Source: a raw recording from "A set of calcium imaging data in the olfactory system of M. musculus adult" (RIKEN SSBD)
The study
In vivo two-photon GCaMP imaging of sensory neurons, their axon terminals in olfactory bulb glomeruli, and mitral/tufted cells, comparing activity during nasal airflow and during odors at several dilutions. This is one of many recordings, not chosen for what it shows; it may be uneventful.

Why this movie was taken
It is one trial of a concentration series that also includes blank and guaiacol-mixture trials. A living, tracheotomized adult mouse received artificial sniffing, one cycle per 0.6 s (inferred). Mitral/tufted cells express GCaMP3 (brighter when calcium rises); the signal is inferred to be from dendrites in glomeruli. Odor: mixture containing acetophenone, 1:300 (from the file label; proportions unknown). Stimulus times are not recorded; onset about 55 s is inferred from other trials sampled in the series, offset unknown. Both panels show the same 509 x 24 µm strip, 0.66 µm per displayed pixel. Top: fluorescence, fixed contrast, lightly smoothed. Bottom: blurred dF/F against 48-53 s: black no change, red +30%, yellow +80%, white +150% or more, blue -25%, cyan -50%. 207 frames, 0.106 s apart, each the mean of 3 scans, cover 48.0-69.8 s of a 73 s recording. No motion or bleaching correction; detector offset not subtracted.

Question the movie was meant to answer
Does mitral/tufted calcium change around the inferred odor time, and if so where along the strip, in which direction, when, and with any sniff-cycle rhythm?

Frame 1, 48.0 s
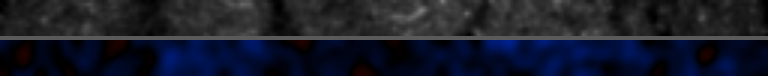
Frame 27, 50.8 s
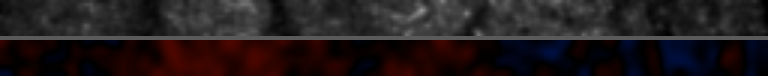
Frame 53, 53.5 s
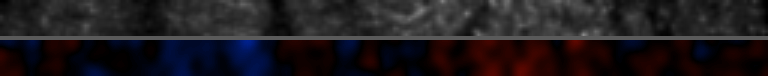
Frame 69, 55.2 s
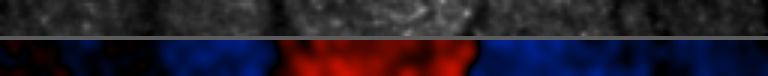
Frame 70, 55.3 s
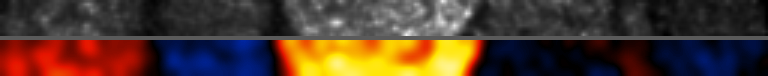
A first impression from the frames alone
Sniff order between glomeruli reverses with odor and stays reversed to the end of the recording. Seen: before odor the right-of-center and far-right tufts lead the second patch by about 0.1 s. Late in the trial they trail it by about 0.15 s, a relative shift of about 0.25 s in a 0.6 s cycle. The far-right lag is still present at 68-69.4 s, when its calcium has fallen most of the way to baseline. According to the summary, the order does not change in the blank. Inference: the persistence makes slow decay of a large calcium signal an incomplete explanation. Changed receptor latency after odor, or lasting early inhibition that trims the first part of each volley, are candidates. Sniff-phase order would then carry a trace of recent odor for several seconds.

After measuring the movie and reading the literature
Smell reverses sniff order between glomeruli for seconds
In all four odor trials checked from one mouse given rhythmic artificial sniffs, two spots in the smell centre that normally peak before a neighbour in each sniff came to peak after it, and still did about eight seconds after the odor seemed to end, which did not happen in the one trial without odor.

The tests that would settle the cause cannot be run here: there is no odor or flow trace, no receptor-terminal or single-cell recording in this strip, and one blank. What follows is firm on timing and open on cause.

In this preparation each artificial sniff sends a pulse of activity through the glomeruli even without odor. In clean air the right-of-center patch (G4) and the far-right patch (G5) peak before the second patch (G2), in 20 of 20 pre-odor windows each from four odor trials. In the last 3.6 s both peak after it in 12 of 12 windows; in the blank neither does in any of 14. In the main movie G5 moves from 75 ms ahead to 159 ms behind and G4 from 102 ahead to 141 behind. Measured without G2, against the blank, the late shifts are 209-224 ms for G5 and 167-228 ms for G4. Averaging three scans does not create this: synthetic lags are recovered within 1 ms on average. Motion, saturation and background do not explain it.

Two parts of the reader's account change. G5 reverses with the odor, but G4 leads in 12 of 12 odor windows and reverses only afterward, in 10 of 12 early post-odor windows. And G5 returns near baseline (6-11%) in only two of four trials; in the main movie it is still 42-48% up.

Slow calcium decay is a poor explanation: the shift exceeds what slower decay can add, and G4 carries more calcium during odor without lagging. Inhibition that trims each volley is weakened, since the volley's fall moves later in all four trials; yet after deconvolution G5 narrows in two of four, so it is not excluded.

My reading is that a late odor-driven volley joins or replaces the early airflow volley, kept going by odorant that clears slowly. In G5 a two-component fit suggests that the early volley is lost by the end, if the late one sits at 160 ms; in G4 an intact early volley plus a late one is enough in both acetophenone trials, and other settings are unstable. Residual odorant is inference, helped by a study that attributes brief post-odor transients to incomplete clearance. A lasting change in receptor or bulb timing is the main alternative.

The nearest paper that I opened describes post-odor patterns lasting seconds. What is left is order within the sniff, in two glomeruli of one mouse, and the likely source paper could not be checked.

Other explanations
1. LASTING NEURAL CHANGE WITHOUT RESIDUAL ODOR, i.e. receptor adaptation, altered receptor latency or a bulb after-state (about 25%). For: the lag persists near baseline calcium in 2 of 4 trials. Against: G4 and G5 are still clearly excited in the other 2, and slow clearance is not excluded.

2. EARLY INHIBITION THAT TRIMS EACH VOLLEY, as sole cause (about 15%). For: G5 dims at odor onset; after deconvolution (0.3 s) G5's volley narrows in 2 of 4 trials (256 to 202, 243 to 211 ms). Against: it widens in the other 2 (221 to 248, 233 to 263 ms), G4's widens in 4 of 4, raw width is about unchanged, and the fall moves later in all 4.

3. SLOW INDICATOR DECAY OR LARGE CALCIUM LOAD (about 3%). Against: a single-exponential filter adds at most 150 ms, and about 73 ms when slowed from 0.1 s to infinity; own-phase shifts of 167-228 ms are seen. G4 has about three times baseline calcium during odor in the main movie without lagging. Deconvolution keeps the reversal. Nonlinear indicator behavior was not modelled.

4. MOTION, NEUROPIL, SATURATION, AVERAGING OR SNIFF-CLOCK DRIFT (about 2%). Against: columns move together, background subtraction and synthetic averaging leave it, and the drift is shared with the blank. An odor-locked change in the airflow itself is unlikely because G2 keeps its phase, but no flow trace exists.

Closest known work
NEAREST OPENED: PMC13066794 (passages read): mouse bulb and locust; post-odor activity is inverted, persists for seconds, and odor stays decodable. Same: a post-odor trace in the mouse bulb. Differs: in the passages read the trace is response pattern, not order within the sniff. It cites Patterson et al. 2013 (odor afterimage; not opened). What is left as new: order within the sniff stays reversed after odor, and in one patch reverses only after odor.
- Iwata et al. 2017 (not available, not opened): by title, phase coding of odor identity on an airflow rhythm. May contain this.
- PMC7378796 (passages read): putative mitral cells fire earlier in the sniff during excitatory odor responses (207 against 269 ms), tufted cells do not. Differs: an advance, during odor.
- PMC6597857 (passages read): artificial inhalation; small transients right after odor attributed to incomplete clearance. Supports residual odor; inhalation at 0.25 Hz, no phase order.
- PMC4672005 (passages read): measures latency against concentration and sniff number. No post-odor order in the passages read.
- PMC8059884 (passages read): diverse glutamate dynamics, some returning slowly to baseline after odor.
- PMC3610170 and PMC13116878 (passages read): sniff-driven and airflow-driven glomerular activity; no post-odor phase reversal in the passages read.

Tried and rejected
Results against or limiting my reading:
- Both patches reversing with odor: rejected; G4 leads in 12 of 12 odor windows.
- G4 just after odor: 2 of 12 windows still lead; means in the guaiacol trials are only +61 (SD 54) and +33 (SD 48) ms.
- Return near baseline: 2 of 4 trials only.
- Loss of the early volley: not needed for G4 in the acetophenone trials, and the fit is unstable at longer late lags.
- Trimming: deconvolved G5 narrows in 2 of 4, so trimming is weakened, not excluded.
- G2 is a weak reference during guaiacol 1:2700, where its rhythm nearly vanishes (SE 14-29 ms) and its own phase shifts +60 ms against the blank; the blank-referenced G5 shift there is still +149 ms.
- G1's airflow loss is only partial (48%) in guaiacol 1:2700, and G2 keeps its rhythm after odor in all 4.
- Concentration dependence: not testable cleanly (two dilutions per mixture at most). Odor timing is inferred. Trial intervals are unknown.

